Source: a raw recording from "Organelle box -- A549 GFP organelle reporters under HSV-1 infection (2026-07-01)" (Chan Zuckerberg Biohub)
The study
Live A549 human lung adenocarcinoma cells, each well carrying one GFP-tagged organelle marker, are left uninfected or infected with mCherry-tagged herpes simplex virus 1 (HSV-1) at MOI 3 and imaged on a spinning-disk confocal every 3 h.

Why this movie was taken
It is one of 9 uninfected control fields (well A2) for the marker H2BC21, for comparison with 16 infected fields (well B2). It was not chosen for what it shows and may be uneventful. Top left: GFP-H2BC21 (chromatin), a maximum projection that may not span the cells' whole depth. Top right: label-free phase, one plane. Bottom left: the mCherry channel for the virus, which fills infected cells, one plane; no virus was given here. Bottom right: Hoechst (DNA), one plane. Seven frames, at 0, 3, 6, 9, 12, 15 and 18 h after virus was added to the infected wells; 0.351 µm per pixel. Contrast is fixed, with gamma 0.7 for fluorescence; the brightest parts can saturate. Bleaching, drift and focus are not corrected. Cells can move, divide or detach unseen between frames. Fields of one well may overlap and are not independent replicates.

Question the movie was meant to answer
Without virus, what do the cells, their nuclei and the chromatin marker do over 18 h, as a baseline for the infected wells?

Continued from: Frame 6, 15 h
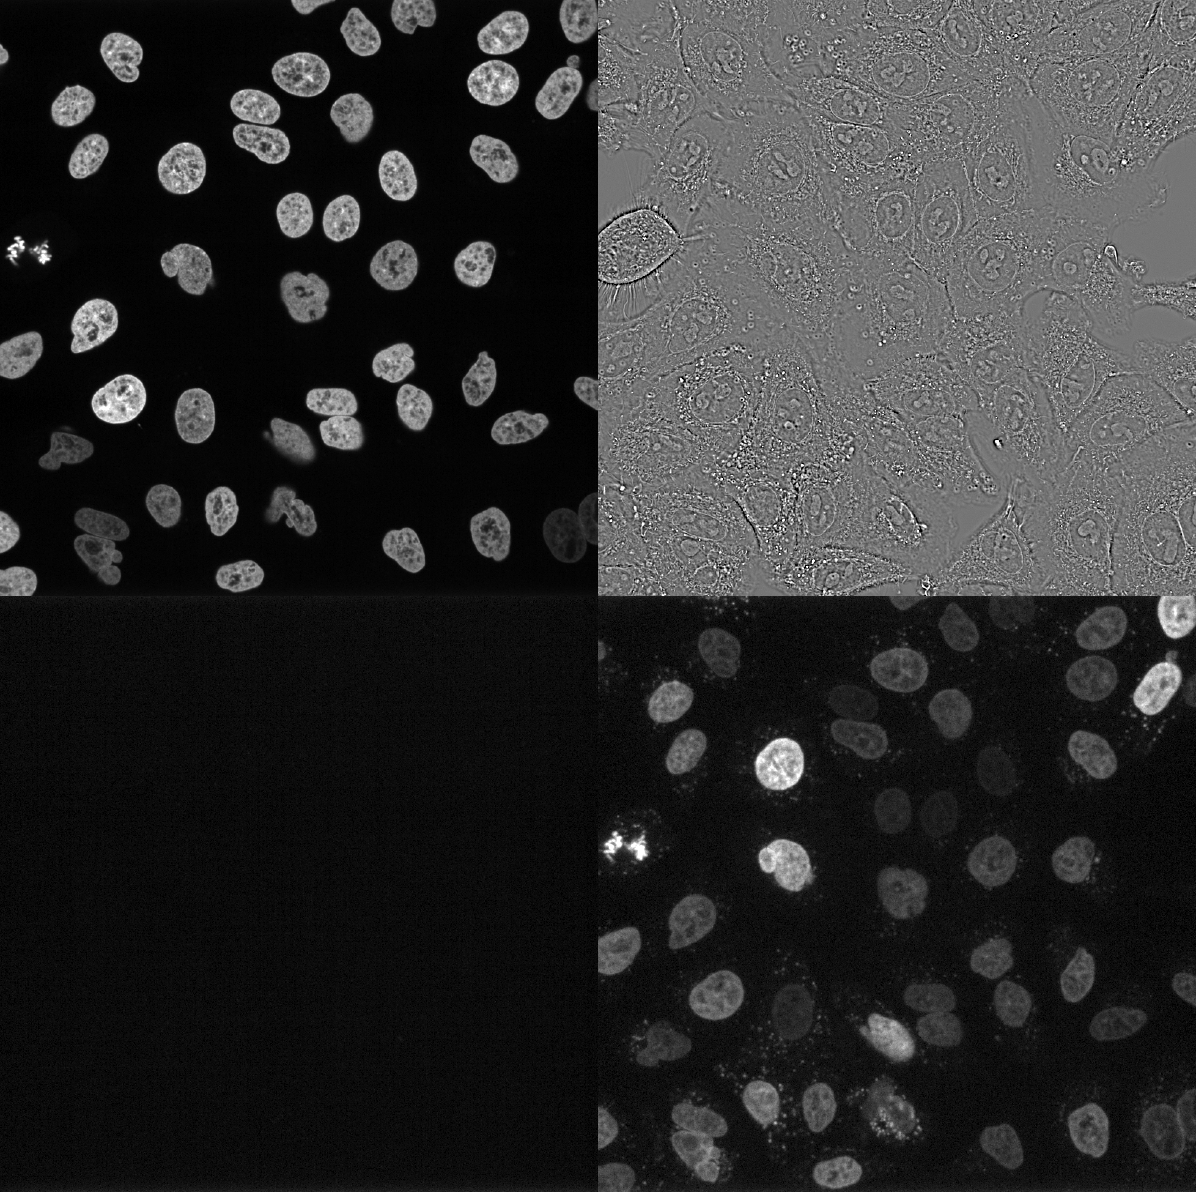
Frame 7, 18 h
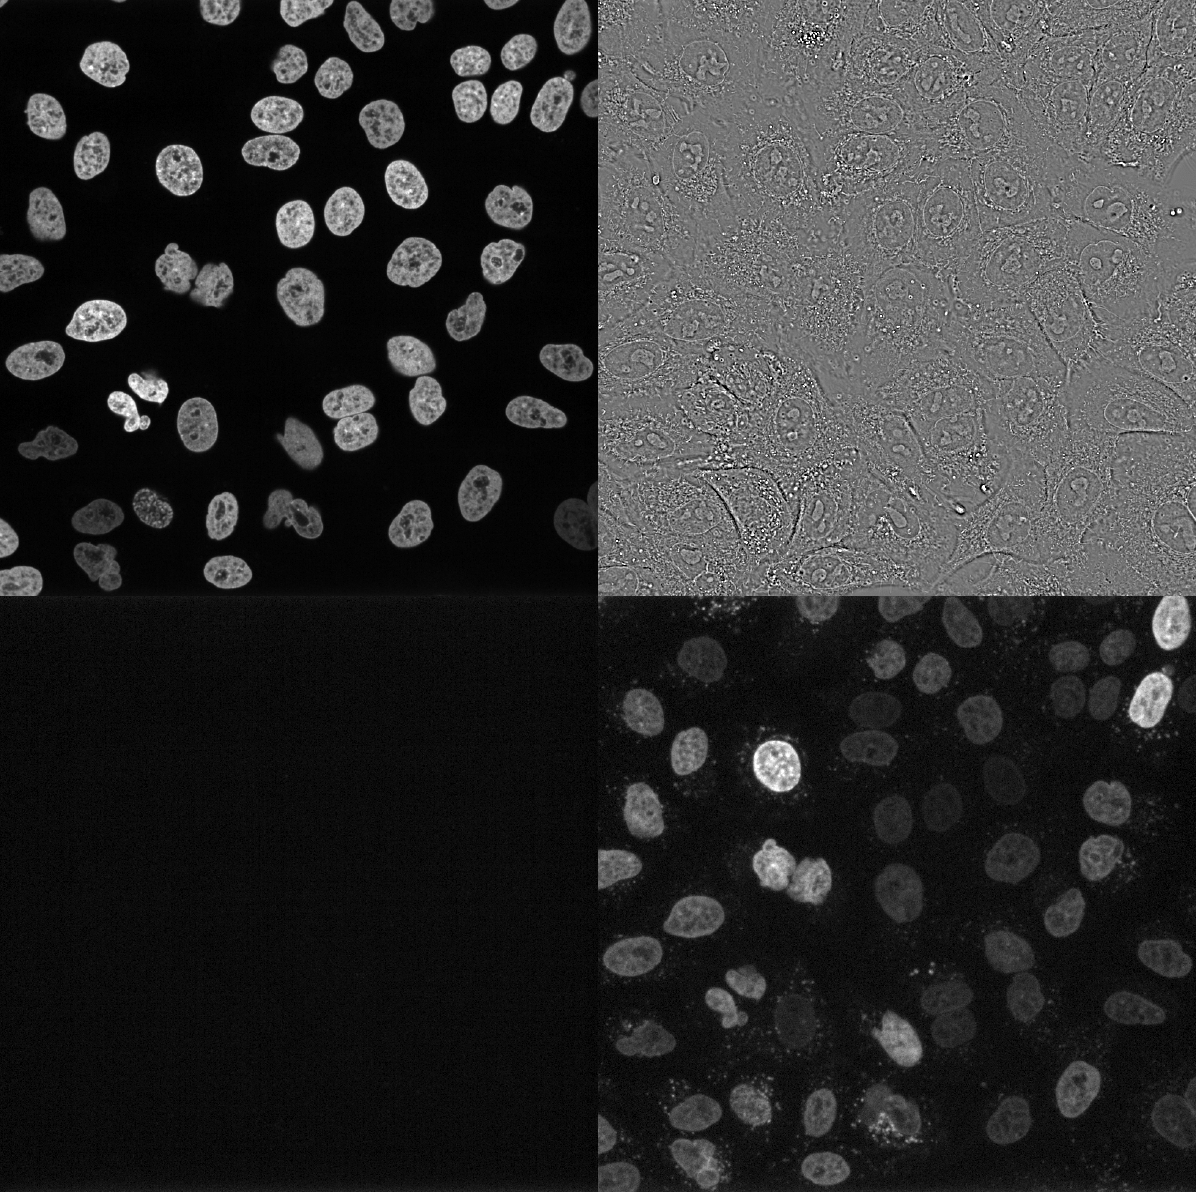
Division continues to the end of this virus-free baseline, and misshapen nuclei take part. The left-edge mitotic cell has probably finished, leaving two interphase nuclei in flattened cells. The Hoechst-bright budded nucleus is replaced by two dimmer, lobed ones, so its deformity did not block division. Below it, the large nucleus with strong H2B has become two compact, bright, crumpled ones, probably very early G1; a small attached bud could be a lobe or a missegregated fragment. Toward the upper right, two nuclei have become four, and one near the top has become two.

A small nucleus low in the main island has gone finely speckled in H2B while its cell drew in its margins. This may be early prophase, but its size leaves stress or early apoptosis possible.

The horseshoe and low budded nuclei persist, whereas the notched central nucleus is smoother. Cells have nearly filled the right-hand gap by spreading and dividing. The virus channel stays empty, so condensed, speckled or lobed chromatin alone cannot diagnose infection.

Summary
A549 cells extend an island epithelium by dividing, spreading and crawling. Chromatin carrying GFP-H2BC21 condenses for segregation, then decondenses inside a newly built nuclear envelope. At 0 h the islands were separated by open substrate, with a newly divided pair and a rounded, probably mitotic cell. Their small daughter nuclei were in interphase by 3 h. More divisions followed, most clearly as prometaphase-like chromosomes and a telophase pair at 9 h and condensed mitotic chromosomes at 12 and 15 h. Between 15 and 18 h about six cells probably completed division; one resulting pair was still compact and probably in early G1.

The number of nuclei in view rose from roughly 36 to 57, including edge nuclei; division explains much of this, migration perhaps some. Open substrate shrank from about a third of the field to almost nothing. Many newborn nuclei began small or lobed and became smoother and larger within 3–6 h, while a few stayed deformed. No death was clearly seen, although a speckled nucleus at 18 h remains uncertain.

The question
This movie answers the question clearly for this field, partly for the well. Without virus, cells stay attached, spread and keep dividing, and the mCherry channel stays at background. Most nuclei keep textured H2B and distinct nucleolar gaps throughout, and H2B brightness falls only slightly. Strong condensation is normally brief: mitotic or compact sister chromatin at 0, 9, 12 and 15 h is replaced by interphase nuclei 3 h later. Lobes, buds and a persistent micronucleus are part of the baseline. No nucleus shows lasting displacement of chromatin to its rim around a large empty centre. In one infected field, by contrast, such rims are present in several nuclei by 6 h and most by 12 h, cells round up, and the area covered by nuclei halves instead of nearly doubling. Two further control fields of this well show similar growth in nuclear cover and stay mCherry-negative, though they are not independent replicates. Frames every 3 h cannot give division lengths or exclude unseen deaths.

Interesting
1. Hoechst does not report DNA content reliably here. Its median nuclear signal falls to about a third over 18 h, with a fall to under half in two other control fields, while H2B loses only about a tenth. Bleaching, dye loss and sharing between daughters could all contribute. Retention also differs between cells: a left-central nucleus dims about threefold without visibly dividing, much as the field does; a central daughter pair stays very dim while enlarging; but an upper-left nucleus holds or slightly gains signal. Bleaching alone should dim all of them. Variable efflux is plausible, since about 6% of A549 cells formed a verapamil-sensitive, Hoechst-low population in other work (PMC6000669), and efflux is known to limit live DNA measurements (PMC6123973). The bright cell might instead be arrested in G2. The field-wide fall is certain, its cause is not. Test with an ABCG2 inhibitor, unilluminated control fields, a FUCCI reporter and fixed-cell DNA staining.

2. Hoechst puncta lie beside some nuclei, strongest around the horseshoe nucleus at 15–18 h, without matching H2B. Their number roughly doubles over 18 h in all three control fields examined, faster than cell cover grows in this one. Dye trapped in lysosomes is likely; mitochondrial DNA or mycoplasma is possible. Confidence is moderate. Test with LysoTracker, mitochondrial DNA labelling and mycoplasma PCR.

3. The central budded nucleus probably divides between 15 and 18 h into lobed daughters, so deformity may be inherited through segregation errors or weak lamina. Newborn nuclei are often lobed anyway, so confidence is low from one case. Test with faster three-dimensional imaging of lamin and centromeres.

